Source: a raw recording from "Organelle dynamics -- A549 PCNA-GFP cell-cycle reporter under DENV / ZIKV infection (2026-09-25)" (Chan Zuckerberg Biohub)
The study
Live A549 human lung adenocarcinoma cells, endogenously tagged with PCNA-GFP and seeded at 70,000 per well, were filmed uninfected (well C2) or infected at MOI 5 with dengue virus (C3) or Zika virus (C4), 33 fields per condition, on the mantis label-free and light-sheet microscope.

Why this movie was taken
It is one field of the uninfected control well, a reference for the infected wells. It was not chosen for what it shows and may be uneventful. Left panel: fluorescence, white = PCNA-GFP, a cell-cycle reporter that marks DNA replication foci in S phase. Right panel: label-free phase of the same field, one plane. There are 91 frames, 30 min apart, from 3 h to 48 h after the other wells were infected; 0.227 µm per pixel. Fluorescence is a projection that may not span the cells' whole depth, reduced in size, at fixed contrast with gamma 0.55; the brightest parts can saturate. Bleaching, drift and focus are uncorrected. No channel reports infection; the virtual-stain channels are not shown. Fields of one well can overlap, so they are not independent replicates.

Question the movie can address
How do the PCNA signal and the cells' appearance, number and behaviour change, if at all, over these 45 h without virus?

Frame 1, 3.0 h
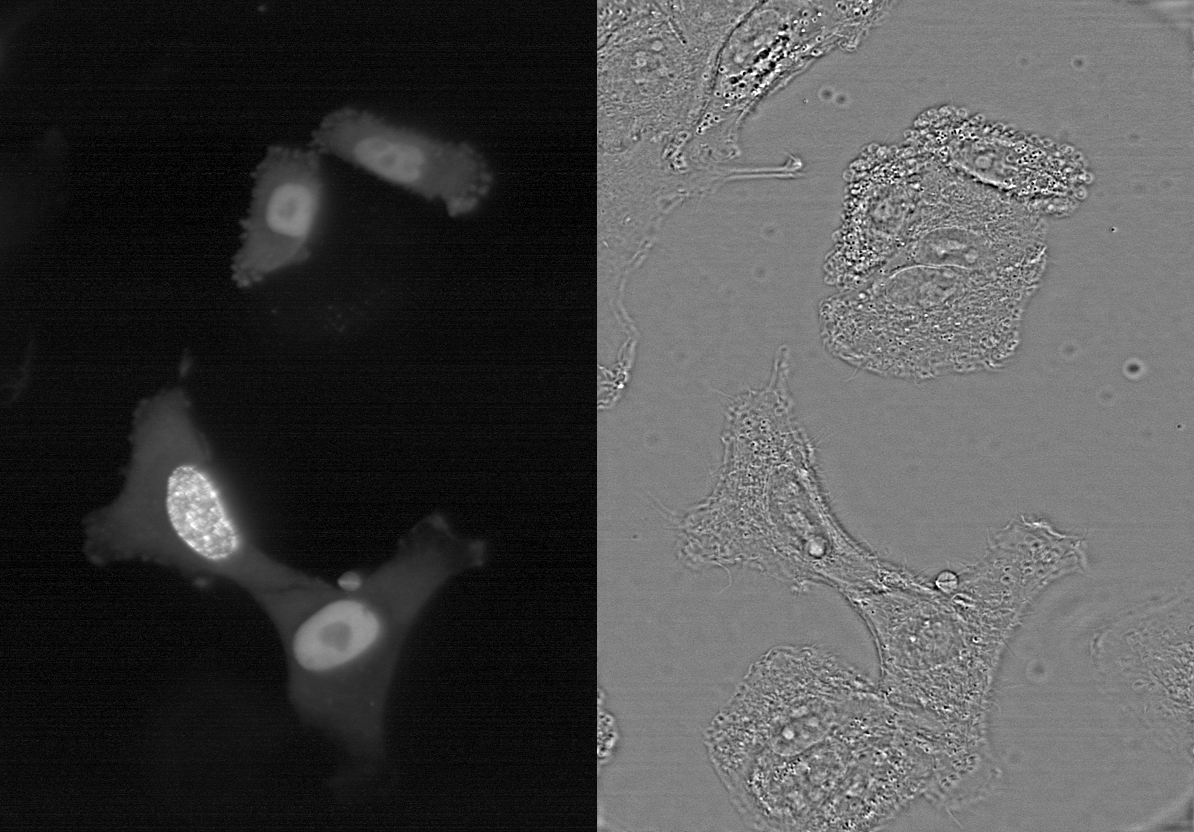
These are A549 lung adenocarcinoma cells, an epithelial line that cycles roughly once a day in good culture, here without virus as the baseline for the dengue and Zika wells. PCNA is the ring-shaped clamp that holds DNA polymerases on the template. In S phase it is loaded at active replication sites and appears as foci; in G1 and G2 it stays diffuse in the nucleus, and it spreads through the cell when the nuclear envelope breaks down in mitosis. The movie can therefore show whether uninfected cells keep replicating, dividing and moving.

At 3 h the cells are sparse, in small groups with open substrate around them. One cell is in S phase: its nucleus is packed with PCNA foci, some along the nuclear rim, which suggests mid S phase, though one frame cannot stage it firmly. Its neighbour holds PCNA evenly in the nucleoplasm, excluded from the nucleolus, so it is in G1 or G2. Two dimmer cells in the upper group also lack foci; their knobbly margins and granular cytoplasm may reflect stress or incomplete spreading. Phase shows several more spread cells with almost no GFP, so the reporter is probably expressed unevenly, and their cycle stage cannot be read here.

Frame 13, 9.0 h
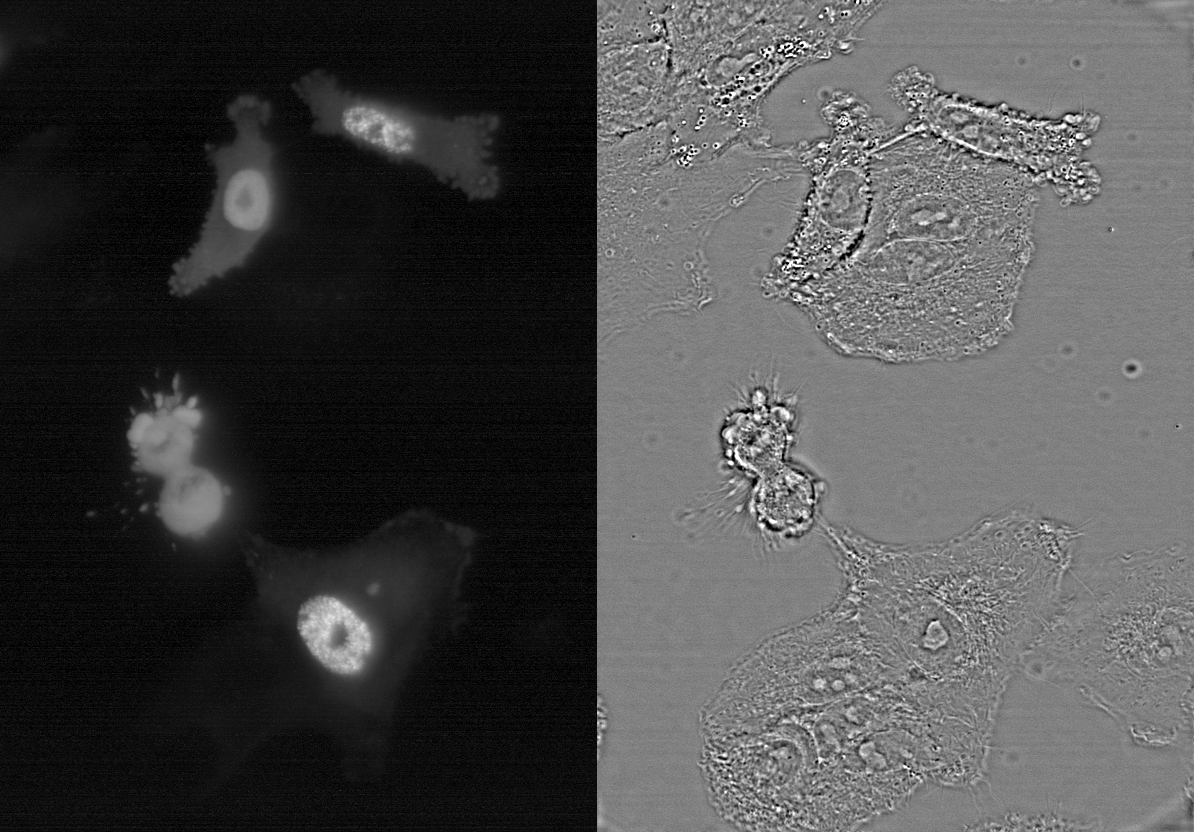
The first S-phase cell finishes replication and divides. Its PCNA foci become coarser through 6.5 h, and only scattered spots remain at 7 h, the late-S pattern in which the last, mostly heterochromatic, DNA is copied. By 7.5 h PCNA is diffuse and excluded from nucleoli, so the clamps have been unloaded and the cell is in G2. At 8.5 h it contracts and its nucleoli fade, as expected in prophase, and at 9 h it is two joined, rounded lobes with PCNA throughout, as expected after nuclear envelope breakdown. Retraction fibres still anchor them, and vigorous blebbing probably reflects cortical contractility during cytokinesis; the pairing argues against death. The end of S to cleavage took about 1.5–2 h.

Its neighbour gains foci between 5 and 6 h, first as bright clusters around the nucleolus, and keeps them, so its earlier diffuse PCNA was G1. The upper elongated cell also enters S, with foci by 8 h, so whatever makes its margin knobbly does not stop its cycle. Its partner stays diffuse. These unsynchronised cells are cycling normally.

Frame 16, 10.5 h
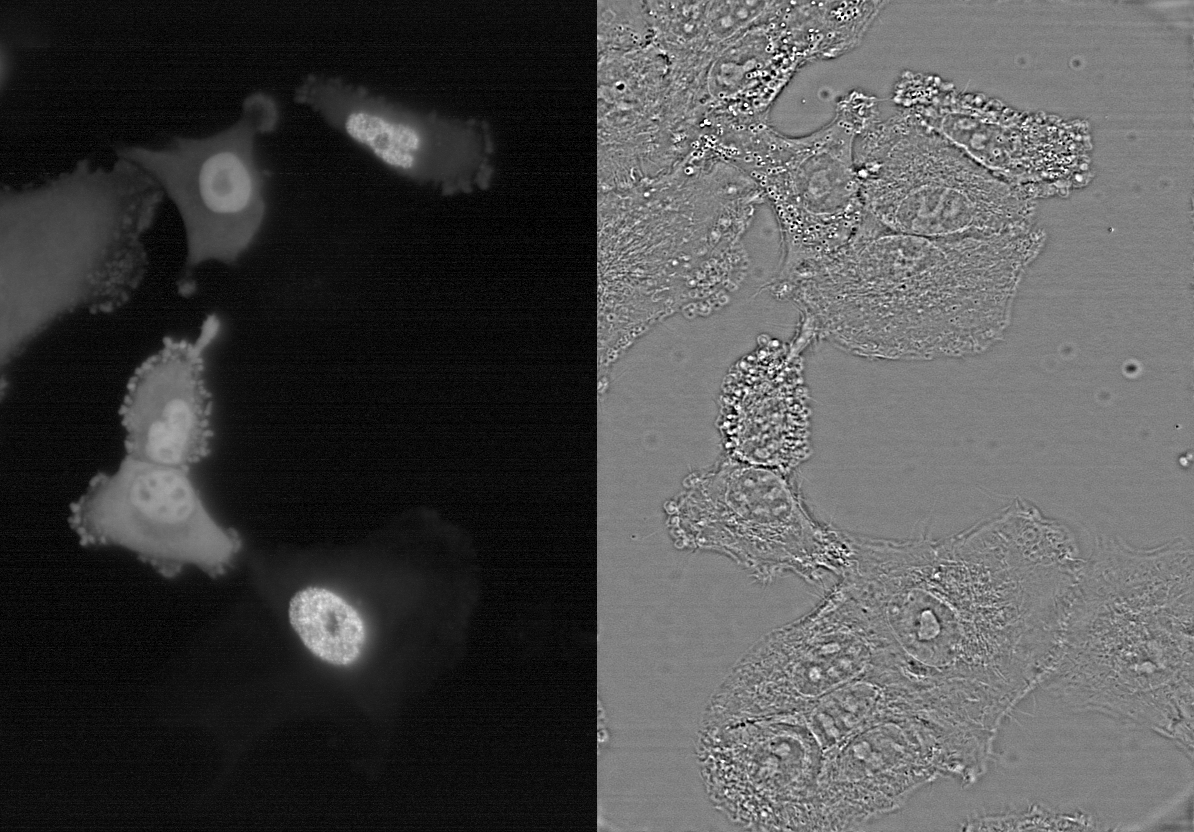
The division is completed successfully. Within 30 min the two rounded daughters flatten and spread, and by 10–10.5 h each has an intact nucleus that concentrates PCNA again, consistent with import through a re-formed envelope. No foci appear, so both are in early G1. Several separate PCNA-free patches in the lower nucleus are probably nucleoli re-forming at multiple chromosomal sites, which often fuse later. The upper daughter's nucleus is lobed, perhaps from uneven reassembly or a segregation error. Much PCNA is still cytoplasmic, and small blebs persist at the spreading margins.

A cell at the field edge pulls back by 9.5–10 h, leaving retraction fibres, then spreads again at 10.5 h with brighter cytoplasmic PCNA than before. That sequence suggests a second mitosis, but its chromosomes and cleavage lie out of view.

Both S-phase cells keep dense foci, so replication continues. The upper diffuse-PCNA cell still has none, but extends a process that reaches the respreading cell.

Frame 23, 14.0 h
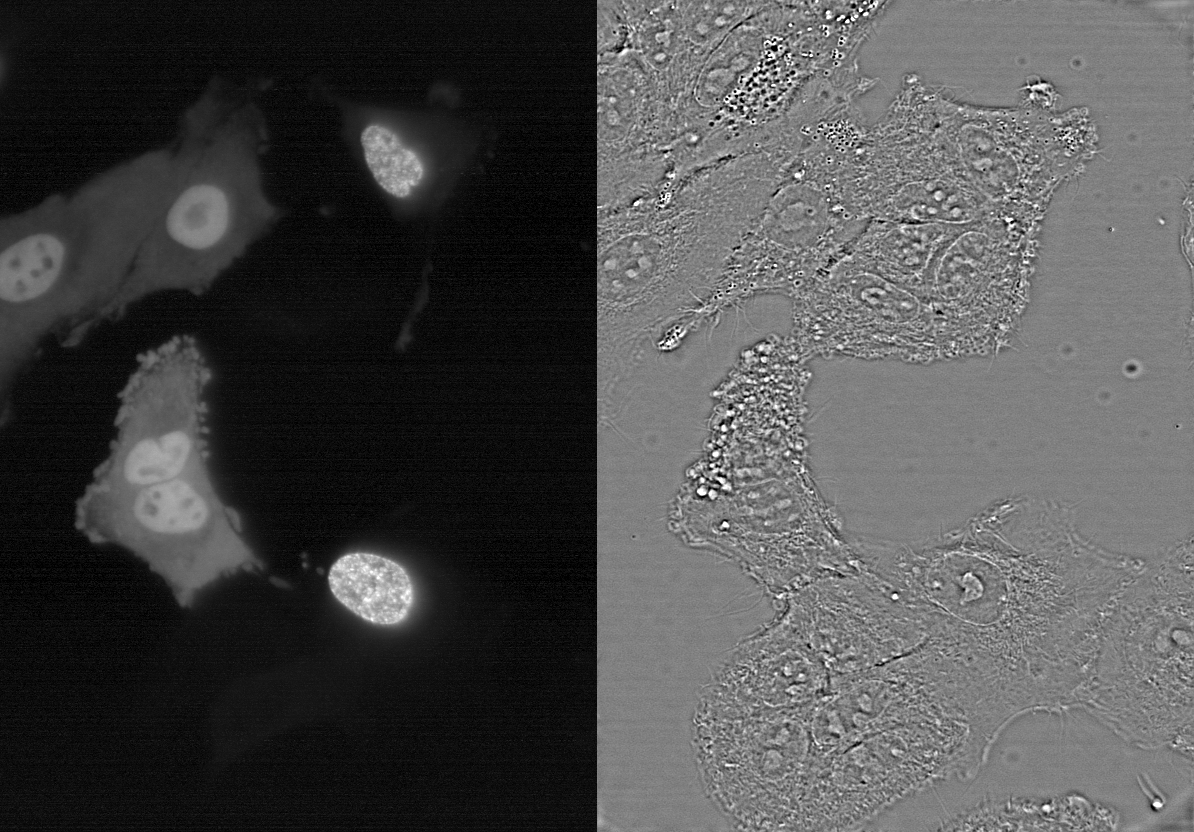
Cells with almost no visible reporter are cycling too. Two in the upper group divide in quick succession: one is rounded on retraction fibres at 11.5 h; by 12 h two smaller cells are respreading there while its neighbour has rounded. By 14 h four flattened nuclei lie where there were two. A third, in the lower group, rounds at 12.5 h with a bar of material across its middle, probably the metaphase plate, and is flat again by 13 h.

The lower S-phase cell's PCNA, gathered in bright clusters when its foci first appeared, is now in dense, sharper foci across its nucleus, some along the rim, suggesting progression from early toward mid S after some 8 h. The upper one also keeps foci, while its knobbly margin largely smooths as it flattens against the group.

The earlier daughters remain focus-free, as expected in G1. Their waist fills in, the nuclei press together, and no clear boundary crosses the cytoplasm. Tightly apposed or overlapping sisters would look like this; so would furrow regression into a binucleate cell.

The edge cell's newly visible nucleus holds diffuse PCNA, compatible with post-mitotic G1. The upper diffuse cell, without foci since 3 h, is probably in a long G1.

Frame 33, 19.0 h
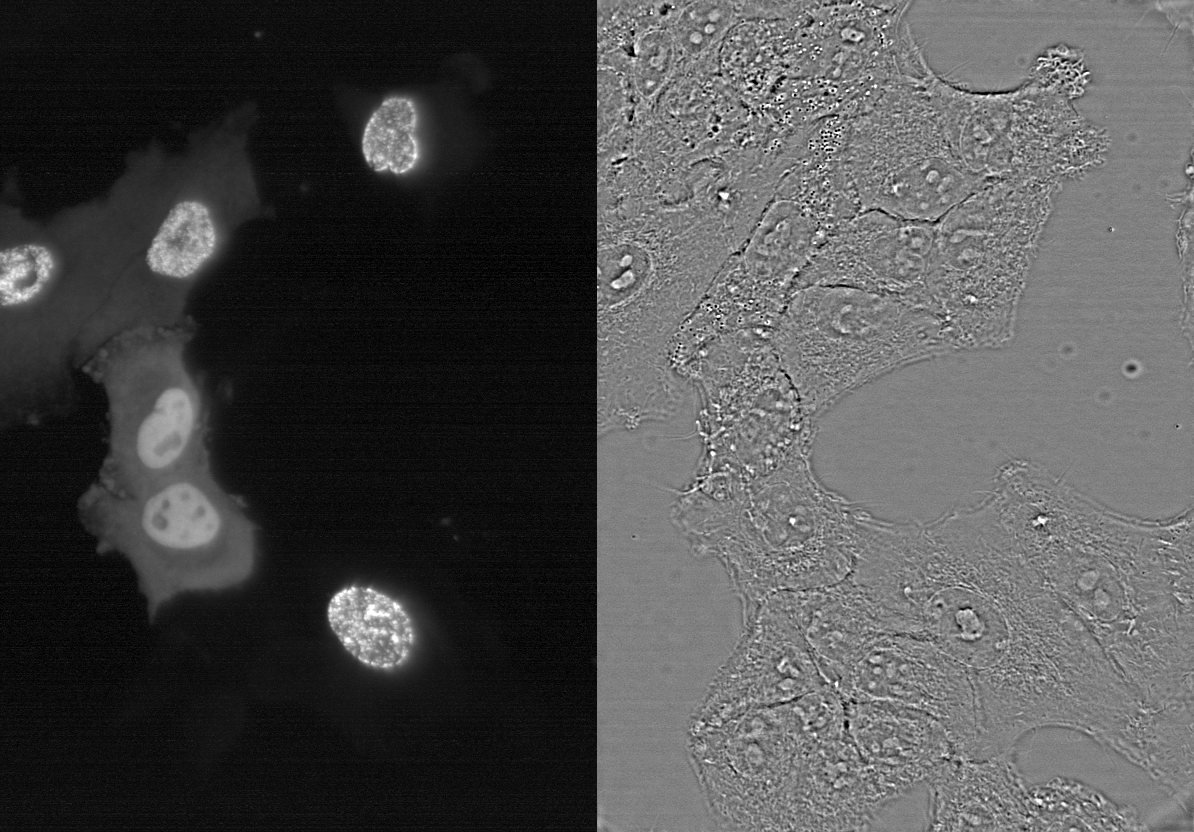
The two focus-free cells of the upper group cross from G1 into S, loading PCNA onto chromatin three hours apart. The one diffuse since 3 h has foci by 15 h, confirming a G1 of at least 11 h. The edge cell follows between 17.5 and 18 h, about 8 h after its presumed mitosis. In both, foci first surround the nucleoli.

The elongated S-phase cell rounds and blebs at 17–17.5 h, then reflattens by 18 h. It keeps its foci and single nucleus, so this was cortical contraction, not mitosis. The lower S-phase cell's foci gather into larger clusters, probably moving toward late S, though some 13 h of replication is long; HeLa cells averaged about 7 h [PMC3447815].

The sister nuclei still lack foci 10 h after division. They separate by 19 h as a waist returns, which favours two apposed daughters over furrow regression without proving it. The upper end now touches the group above.

Reporter-poor cells keep dividing. In the lower group one rounds at 16.5 h and is flat again by 17 h with two nuclei there by 17.5 h, while its neighbour's chromatin condenses at 17.5 h and forms two rounded daughters by 18 h. A droplet-laden cell in the upper group rounds at 18 h and has cleaved by 18.5 h.

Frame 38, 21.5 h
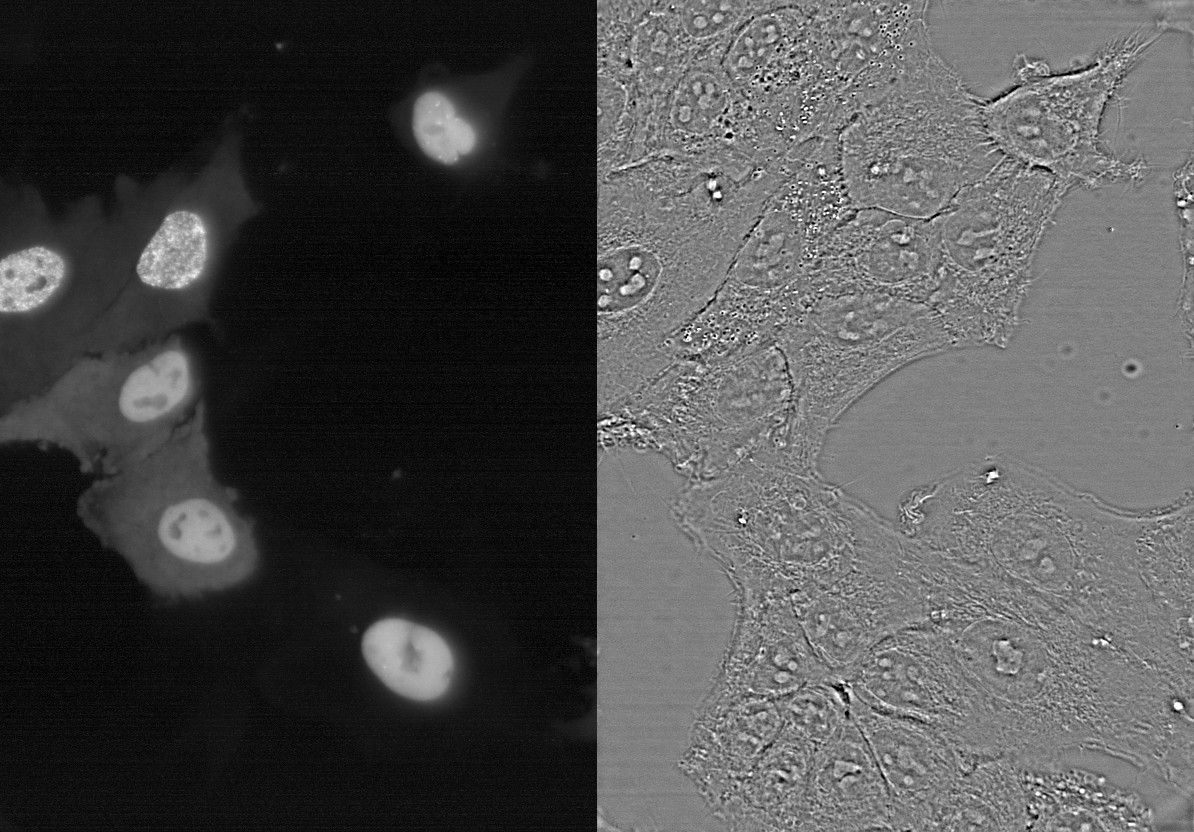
Two cells reach the end of replication about an hour apart. In the lower S-phase cell, PCNA gathers into large clusters by 20 h, persists as a few mostly peripheral spots at 20.5 h and is diffuse by 21 h, so the last clamps have been unloaded and the cell has entered G2. The elongated cell follows, with coarse clusters at 21 h and only a few spots left in its lobed nucleus at 21.5 h. S phase lasted about 15 h and about 13.5 h respectively, but the final clearance took about an hour or less. The elongated cell meanwhile contracts at 19.5 and 20.5 h and respreads each time, again without mitosis.

The two upper cells that entered S later keep finer, dense foci, as expected earlier in replication.

The sister cells pull apart, with a clear boundary and a partial gap between their cytoplasms, strongly favouring completed cytokinesis over a binucleate cell. Neither has foci 12 h after division.

Another reporter-poor cell in the lower group rounds at 20 h and appears as two flattened daughters by 20.5 h.

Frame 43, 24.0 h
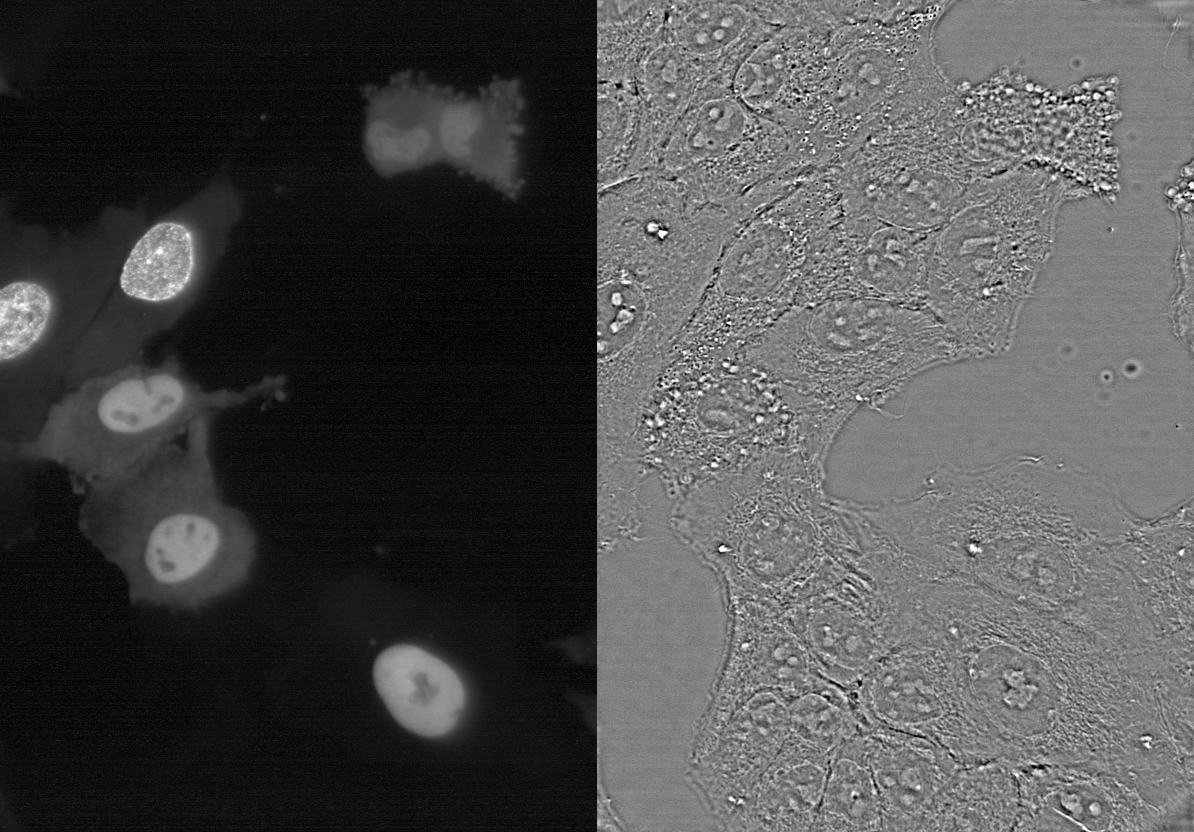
The elongated cell clears its last replication clamps and divides almost at once. Its remaining PCNA spots are gone by 22 h. By 22.5 h it is a sphere with PCNA spread throughout, as expected after nuclear envelope breakdown, and by 23 h it has cleaved into two lobes. The daughters then respread with vigorous surface blebbing, and PCNA is higher in two nuclei by 24 h, consistent with renewed import. G2 therefore lasted about an hour or less, and its earlier contractions did not prevent division. The lower cell, by contrast, is still in G2 with diffuse PCNA at least 3 h after finishing S phase, so G2 length varies here.

The two upper S-phase cells keep dense foci. In the one that entered by 15 h, PCNA increasingly marks the nuclear rim and some larger internal clusters, suggesting mid S.

The sister cells remain focus-free 15 h after division, still in a long G1 or perhaps paused. The upper sister becomes blebby and vesicular at its margin and extends a thin, knobbly process, probably protrusive exploration or cortical remodelling.

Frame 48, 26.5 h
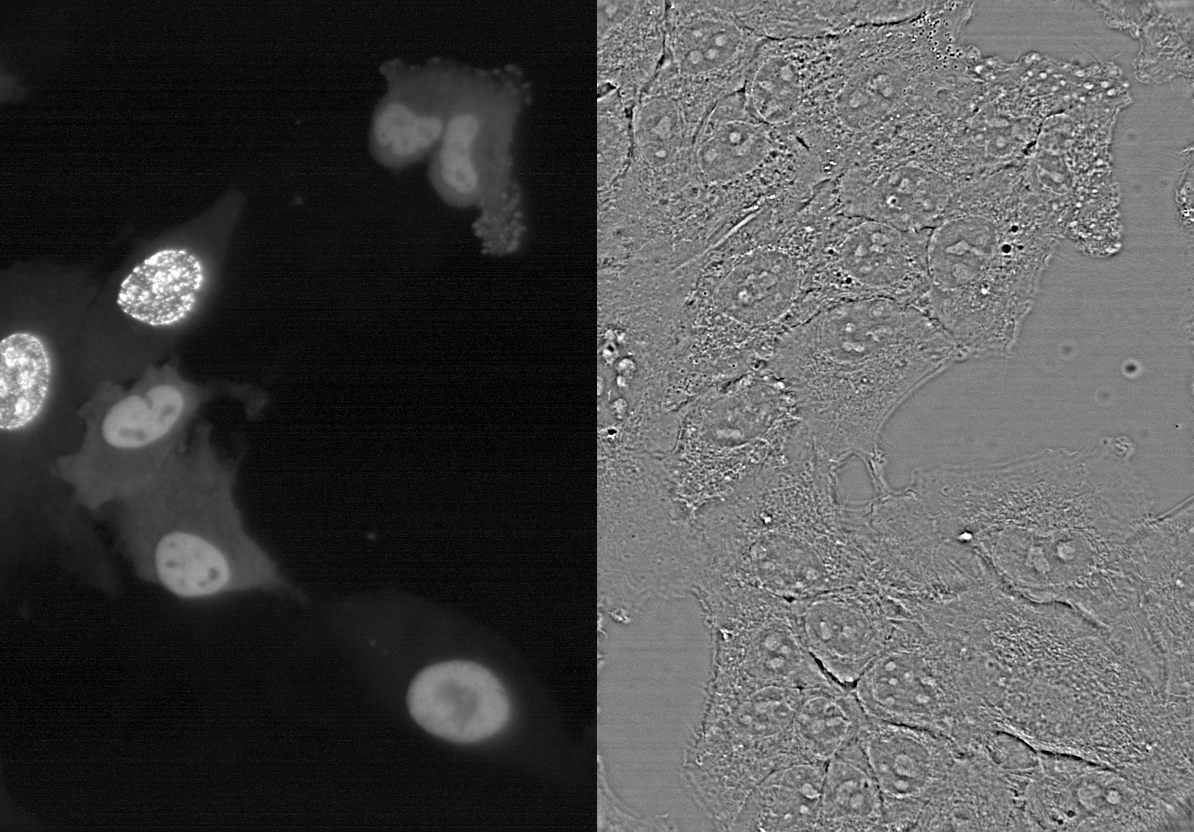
The lower cell appears to be ending G2 and entering mitosis, about 5.5 h after its last replication clamps were unloaded. By 26.5 h PCNA has fallen in its nucleus and risen in the cytoplasm, the nucleolar shadow has blurred, and phase no longer shows clear nucleoli or a nuclear outline. The envelope is probably just becoming permeable; the cell has not yet rounded.

The two upper S-phase cells move further through replication. In the fully visible one, fine, dense foci give way from 25.5 h to fewer, larger, brighter spots, suggesting a move from mid toward late S. The edge cell also shows larger clusters.

The elongated cell's daughters re-import PCNA and regain nucleoli, consistent with early G1. Their lobed nuclei press together and no boundary is clear, so complete separation is unproven.

The older sisters remain focus-free at 17.5 h. The upper one's process retracts and then regrows, while its vesicular margin subsides, favouring reversible remodelling over injury.

